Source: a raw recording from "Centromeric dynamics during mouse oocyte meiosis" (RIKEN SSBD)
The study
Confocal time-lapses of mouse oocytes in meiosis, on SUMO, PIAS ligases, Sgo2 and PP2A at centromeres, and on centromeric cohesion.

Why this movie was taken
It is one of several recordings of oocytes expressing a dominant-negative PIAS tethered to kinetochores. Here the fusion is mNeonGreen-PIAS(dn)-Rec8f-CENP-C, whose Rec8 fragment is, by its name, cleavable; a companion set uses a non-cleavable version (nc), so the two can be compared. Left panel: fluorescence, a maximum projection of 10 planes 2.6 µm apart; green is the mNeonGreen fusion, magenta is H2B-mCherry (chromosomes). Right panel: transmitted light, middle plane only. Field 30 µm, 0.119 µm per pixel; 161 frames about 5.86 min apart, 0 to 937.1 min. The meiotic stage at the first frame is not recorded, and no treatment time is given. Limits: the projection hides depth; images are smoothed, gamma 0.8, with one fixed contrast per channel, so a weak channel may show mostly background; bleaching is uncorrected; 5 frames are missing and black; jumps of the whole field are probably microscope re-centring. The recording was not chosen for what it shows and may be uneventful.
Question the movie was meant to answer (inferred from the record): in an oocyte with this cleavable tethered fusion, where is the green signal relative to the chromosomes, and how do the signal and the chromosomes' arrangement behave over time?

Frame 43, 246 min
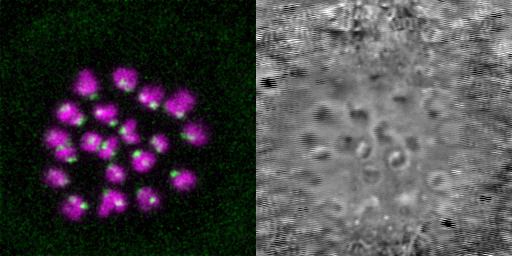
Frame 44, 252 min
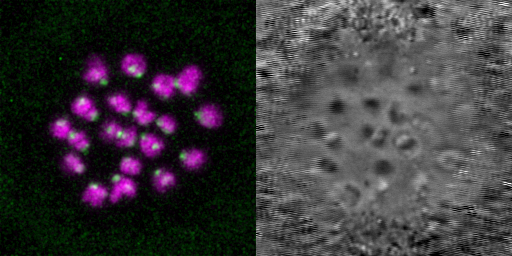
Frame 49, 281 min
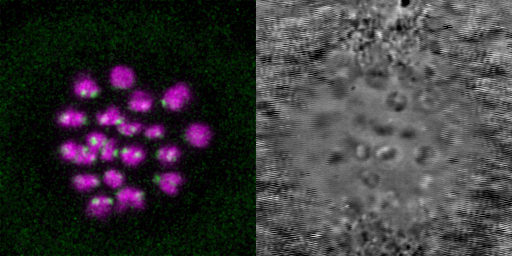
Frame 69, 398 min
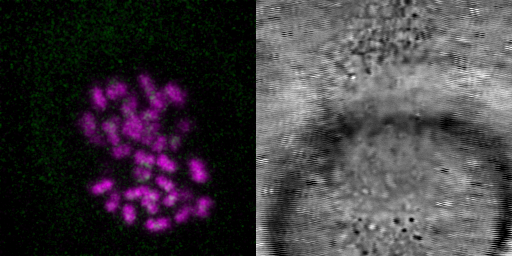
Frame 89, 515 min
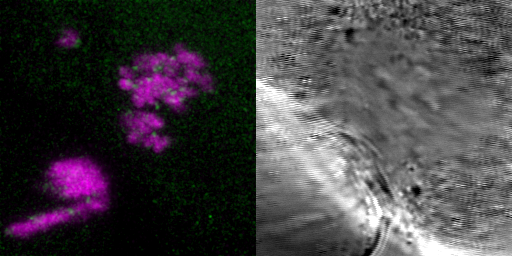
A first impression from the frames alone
The cleavable fusion is lost within minutes, but after homologues begin to part. Seen: mNeonGreen foci are distinct at 387 min, when bivalents are already breaking up, fade by 392 and are weak diffuse patches by 398. Relative to H2B the signal is about half by 404. Known: separase cuts Rec8, and Sgo2-PP2A shields it at centromeres. Inference: a tether at the kinetochore may be cut later than arm cohesin, so one anaphase could show two cleavage times by location. H2B also dims at 398, so depth contributes, and the 6 min sampling allows only one or two frames of lag.

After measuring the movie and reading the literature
Kinetochore dots fade in both tether types
When paired chromosomes separate in mouse eggs, dots of a cleavable tethered protein fade within minutes in 3 of 3 eggs examined, but dots of a non-cleavable version fade at about the same time in 3 of 3, so the fading alone does not show when, or whether, the tether is cut.

At anaphase I, separase cuts Rec8 cohesin along chromosome arms and homologues part. In this oocyte a dominant-negative PIAS is held at kinetochores through a Rec8 fragment that should be cut too. The first reader saw its green dots fade after parting began and suggested that kinetochore tethers are cut later than arm cohesin.

The tests that claim needs were either failed or cannot be run. Failed: absence of the fade with a non-cleavable tether. Not possible here: sub-minute sampling, depth-corrected stacks, an arm or chromatin-wide sensor in the same oocyte, and Sgo2 loss.

The fade is seen. Main-movie foci stand at 0.78 of their earlier brightness at 387 min, when parting is first visible, then 0.46, 0.39 and 0.25; relative to H2B, 0.94, 0.61, 0.56 and 0.38. 'Lost' is too strong: dim foci remain in all green frames viewed, and allowing for half the kinetochores leaving the field, foci three frames after parting are 0.33-0.41 in the three cleavable movies. In two of three they recover to 0.85-0.90.

In three of three non-cleavable movies foci fade as well. With anaphase aligned by chromosome spread, foci at first parting are 0.78, 0.95, 0.86 (cleavable) and 0.53, 0.81, 0.95 (non-cleavable), and one frame later 0.44-0.52 and 0.52-0.67. My earlier statement that the non-cleavable foci fell first was an alignment error and is withdrawn. A shared time course cannot date cleavage.

Some loss specific to the cleavable fusion is possible. Three frames after parting its foci are 0.22-0.30 against 0.32-0.56. But the H2B-normalised values overlap, neighbouring frames overlap, and three oocytes against three cannot settle it. That separase causes the difference is inferred from the construct name.

Projection could produce part of this: widely spaced planes, a turning spindle and clumping dyads all dim or merge foci, and H2B dims in all six movies. I cannot separate these from molecular loss.

The biology proposed has precedent. Endogenous centromeric REC8 outlasts arm REC8 under SGOL2 control in mouse oocytes (PMC8629431), and chromatin-wide Rec8 and Scc1 sensors are cleaved late in meiosis I (PMC12017502). Nothing new is established beyond these. The likely source paper, Ding et al. 2018, could not be read, so whether it plots this remains unverified.

The observation holds in part, the lag is not supported, and interest is low.

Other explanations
1. Kinetochore tether cut later than arm cohesin (first reader), about 10%. For: cleavable foci still 0.78-0.95 at first visible parting in 3/3, then about 0.5 one frame later. Against: non-cleavable foci follow the same course, 0.53-0.95 then 0.52-0.67. The tests it needs - an arm or chromatin-wide sensor in the same oocyte, sampling below 1 min, full stacks, Sgo2 loss - cannot be run on these data.
2. Imaging and geometry alone, no cleavage-specific loss, about 25%. For: overlap in foci/H2B; H2B dims in 6/6. Against: raw foci at +3 and +1..+3 means (0.37, 0.36, 0.39 against 0.59, 0.54, about 0.43) do not overlap, narrowly for L1.
3. Complete cleavage, then reloading of uncut fusion: under 10% as the main account. For: rebound in L47 and L57. Against: non-cleavable foci rebound too (0.8-1.15); foci never vanish; the main movie barely rebounds.
4. Bleaching: rejected; decline through meiosis I is slow and signals rebound.

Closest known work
Nearest: PMC8629431 (Ogushi 2021; passages opened). In mouse oocytes arm REC8 disappears at anaphase I onset, centromeric REC8 persists and fully disappears only after telophase I; all go together without SGOL2. Same: location-dependent cleavage times. Differs: endogenous REC8, fixed cells, super-resolution. Left as new: nothing established; only the untested question whether a CENP-C-tethered Rec8 fragment behaves the same.
PMC12017502 (passages opened): H2B-anchored Rec8 and Scc1 sensors are cleaved with the same timing; activity falls in the last 30 min before polar body extrusion. Differs: no kinetochore tether.
PMC12436617 (passages opened): live chromatin Scc1 sensor in mouse oocytes; none cleaved without functional separase.
PMC4412405 (passages opened): C. elegans GFP::CPAR-1 falls to 0.04 in 60 s, uncleavable mutant 0.85. Unlike here, the control holds its signal.
PMC9656630 (passages opened): review.

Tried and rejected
My own earlier claim that non-cleavable foci are lower at first parting is withdrawn: it came from setting mut L1 one frame late. Shifting two or all three non-cleavable movies one frame earlier gives 0.81-1.01 at frame 0.
Whole-mask and brightest-100-pixel means: dominated by crowding and slow decline. First green/H2B integral: unstable because cytoplasmic green surrounds the spindle.
Could processing produce it? In part. A maximum projection of planes 2.6 µm apart can miss or dim 0.5 µm foci as the spindle turns, merges foci, and raises H2B as dyads clump; smoothing lowers peaks; gamma was undone only approximately. The top-20 choice deepens the fade. Chromosomes touch the image edge after parting in L47, L57, mut L9 and mut L1; mut L9 +4 (56% at edge) was not used. No raw stacks were available to correct depth.
A search for a CENP-C-tethered separase sensor found none.

